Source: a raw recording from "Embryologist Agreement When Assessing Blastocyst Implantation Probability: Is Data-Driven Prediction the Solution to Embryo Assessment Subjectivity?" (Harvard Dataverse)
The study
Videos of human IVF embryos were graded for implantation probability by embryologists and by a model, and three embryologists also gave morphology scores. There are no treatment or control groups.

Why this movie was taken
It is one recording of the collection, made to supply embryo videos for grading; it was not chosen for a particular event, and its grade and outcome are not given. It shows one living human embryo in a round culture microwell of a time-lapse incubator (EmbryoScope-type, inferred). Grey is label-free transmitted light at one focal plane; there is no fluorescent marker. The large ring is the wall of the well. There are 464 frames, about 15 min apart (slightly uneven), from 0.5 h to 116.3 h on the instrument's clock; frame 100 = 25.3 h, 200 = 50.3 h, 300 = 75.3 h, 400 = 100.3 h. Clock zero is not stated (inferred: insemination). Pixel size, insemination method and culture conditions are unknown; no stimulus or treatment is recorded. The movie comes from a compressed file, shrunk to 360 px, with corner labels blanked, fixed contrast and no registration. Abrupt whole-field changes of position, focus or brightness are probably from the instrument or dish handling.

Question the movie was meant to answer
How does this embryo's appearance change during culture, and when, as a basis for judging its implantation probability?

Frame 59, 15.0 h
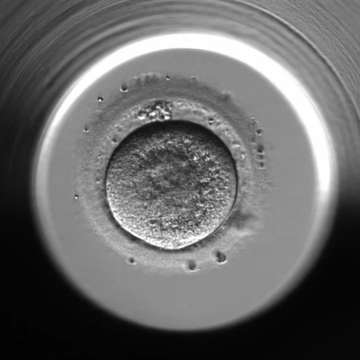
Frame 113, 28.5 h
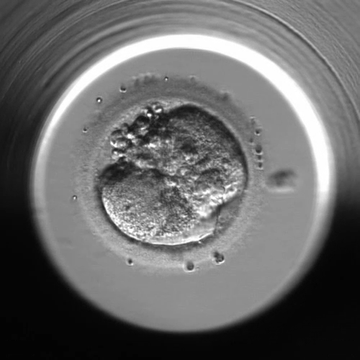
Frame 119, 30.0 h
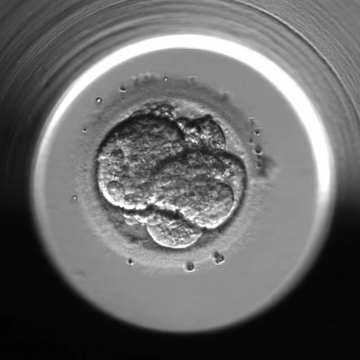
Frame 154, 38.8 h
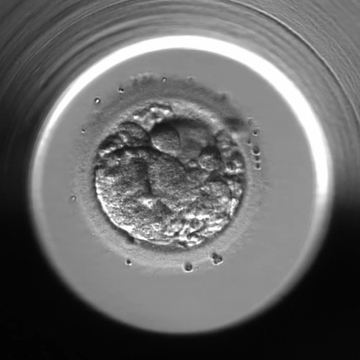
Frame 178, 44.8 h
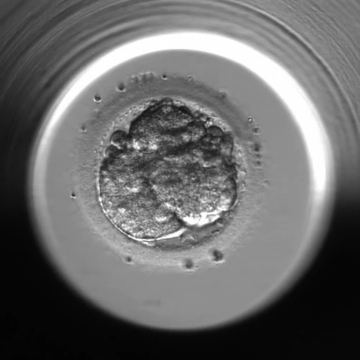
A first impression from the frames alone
Four cell-like bodies after the first cleavage collapse into one fragment-rimmed mass. Seen: at 30.0-30.3 h four granular bodies with sharp, cell-like borders are visible (two large, two smaller). By 33.5 h most of those borders are gone; one broad mass fills the zona, rimmed by small bodies. Focus is similar because the zona remnants stay sharp. Known: reverse cleavage and multipolar first divisions occur in human embryos, and both can produce binucleate or aneuploid cells. Inference: one multipolar or unstable cytokinesis may have made several lobes that partly re-fused while others broke into fragments. Rotation and overlap are real alternatives, since the embryo turned at 29-30 h.

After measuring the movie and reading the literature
Messy first division probably settles into two cells
After its first division this human embryo churned for about three hours and briefly looked four-celled, then probably settled as two cells among fragments, although one view cannot prove that the cells never joined.

Untested first: one unlabelled focal plane cannot show whether membranes rejoin, and in the middle of the event (frames 124-131) no border of fixed position is measured. The claim kept is therefore modest: this embryo probably, at about 60%, had two blastomeres plus fragments, not four cells becoming one.

Before: the zygote divides with a two-sided furrow at frame 110 and sheds fragments at the furrow by 111. The cells then churn; change inside the zona is 24-32 grey levels per frame until 121, against 16-22 afterwards, while the zona stays still. The four-body view at frame 119 falls within the churning. The lower body holds roughly 3-4% of zygote volume, and is better called a large fragment; that it lacks DNA is an inference from size (review).

Between: the lower body goes from view as granular debris takes its place. The border between the upper-right body and the right cell fades by frame 126 in one window, with the loss of a notch in the outline. But depth rises again at 131-133 and the second window is not monotonic. A lobe drawn back, a lobe turned out of view and a real partial fusion all remain possible.

After: by eye a left and a right body are present in frames 124-128. A line deeper than any of 30 zygote frames is found in 5 of 8 frames of 124-131, 7 of 7 of 132-138, 6 of 9 of 139-147 and 25 of 28 of 148-175. It keeps one place in 134-138 and in 165-175; elsewhere it moves and may be a fragment edge. The same detector finds known two-cell borders in 9 of 9 VMXN and 8 of 9 ISUK frames. Three large bodies appear at frames 176-179, about 16.5 h after first cleavage, and the right one then lengthens and indents. A small handling or focus change near those frames cannot be excluded.

Other embryos: LKBG_665 shows a similar lobed phase, ISUK_670 a related tangle one division later, and VMXN_793 none: 1 of 3.

The record does not mention the event; the paper was not available. The nearest opened paper, PMC5206428, counts chaotic and reverse cleavage, and reviews describe pseudo-fragmentation and fragment reabsorption. Nothing new is shown. The use of this movie is as a warning that two stills can miscount cells in a turning, fragmenting embryo.

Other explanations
1. Partial refusion of a separate lobe-cell with the right cell. For: border and notch go in the same few frames, also in LKBG. Against: may have been connected out of plane all along; depth rebounds at 131-133. Needs depth and membrane data. About 20%.
2. Full reverse cleavage to one cell, then a new division. For: no fixed border measured in frames 124-131. Against: two bodies by eye in 124-128, stable line in 134-138 with no furrow noticed between. About 8%.
3. Multipolar first division with all bodies true cells, later stacked. For: uneven bodies, fragments, three large bodies at 179. Against: two-sided furrow at 110; lower body very small. About 10%.
4. Focus, drift or splice as the whole cause: about 2%; zona steady in frames 119-133.
Could projection, averaging or excerpting have made it? No projection or averaging is recorded, and every frame is kept. But one focal plane of a rotating embryo does hide stacked borders, and choosing frames 119 and 133 as stills made a gradual change look like a collapse. Compression and shrinking to 360 px also weaken faint borders.

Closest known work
Nearest opened: PMC5206428 (passages). Same: chaotic cleavage (ruffling, multiple furrows, uneven blastomeres, many fragments; 7/53, 13.2%) and reverse cleavage (blastomere fusion or failed cytokinesis; 6/53, 11.3%). Differs: its first-cycle chaotic cleavage lacks a bipolar furrow; here one is seen. Left as new: nothing shown; only a possible lobe taken back after a bipolar furrow, 2 of 4 movies by eye.
PMC9356443 (opened): reverse cleavage in 400 of 1,453 biopsied blastocysts, similar across ploidy groups; differs in that fusion to one cell is not shown here.
PMC11092204 (opened): pseudo-fragmentation, internalised fragments, 45 um cutoff; covers transient bodies.
PMC8836137 (opened): fragment internalisation.
PMC10875028 (opened): fragments reabsorbed by parent or fused with neighbour; has DNA data, this movie has none.
PMC13218983 (opened): abnormal cleavage 44.1% of 138,178; chaotic 4.5%.
PMC4831697 (opened): daughter blastomere turning into fragments.
PMC5575028 and PMC11199590 (not opened; search only): tripolar mitosis; spindle shape.

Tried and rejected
Total dark-ridge length: 293 px at frame 119, 338 at 133; fragment edges replace body borders, so it does not test the claim and misses the faint line at 127. Tilted-line depth: ISUK control 12-41 at most two-cell frames but 6 at frame 110. Any-angle line: controls VMXN two-cell 9 of 9 above its own zygote maximum, ISUK 8 of 9; here it cannot tell a cell border from a fragment edge. So absence by any of these is weak and presence alone is not proof of two cells. Pronuclei: light spots at frames 84-100 but no readable count. Nuclei after 36 h could not be counted. Spheroid volumes from one plane are rough.

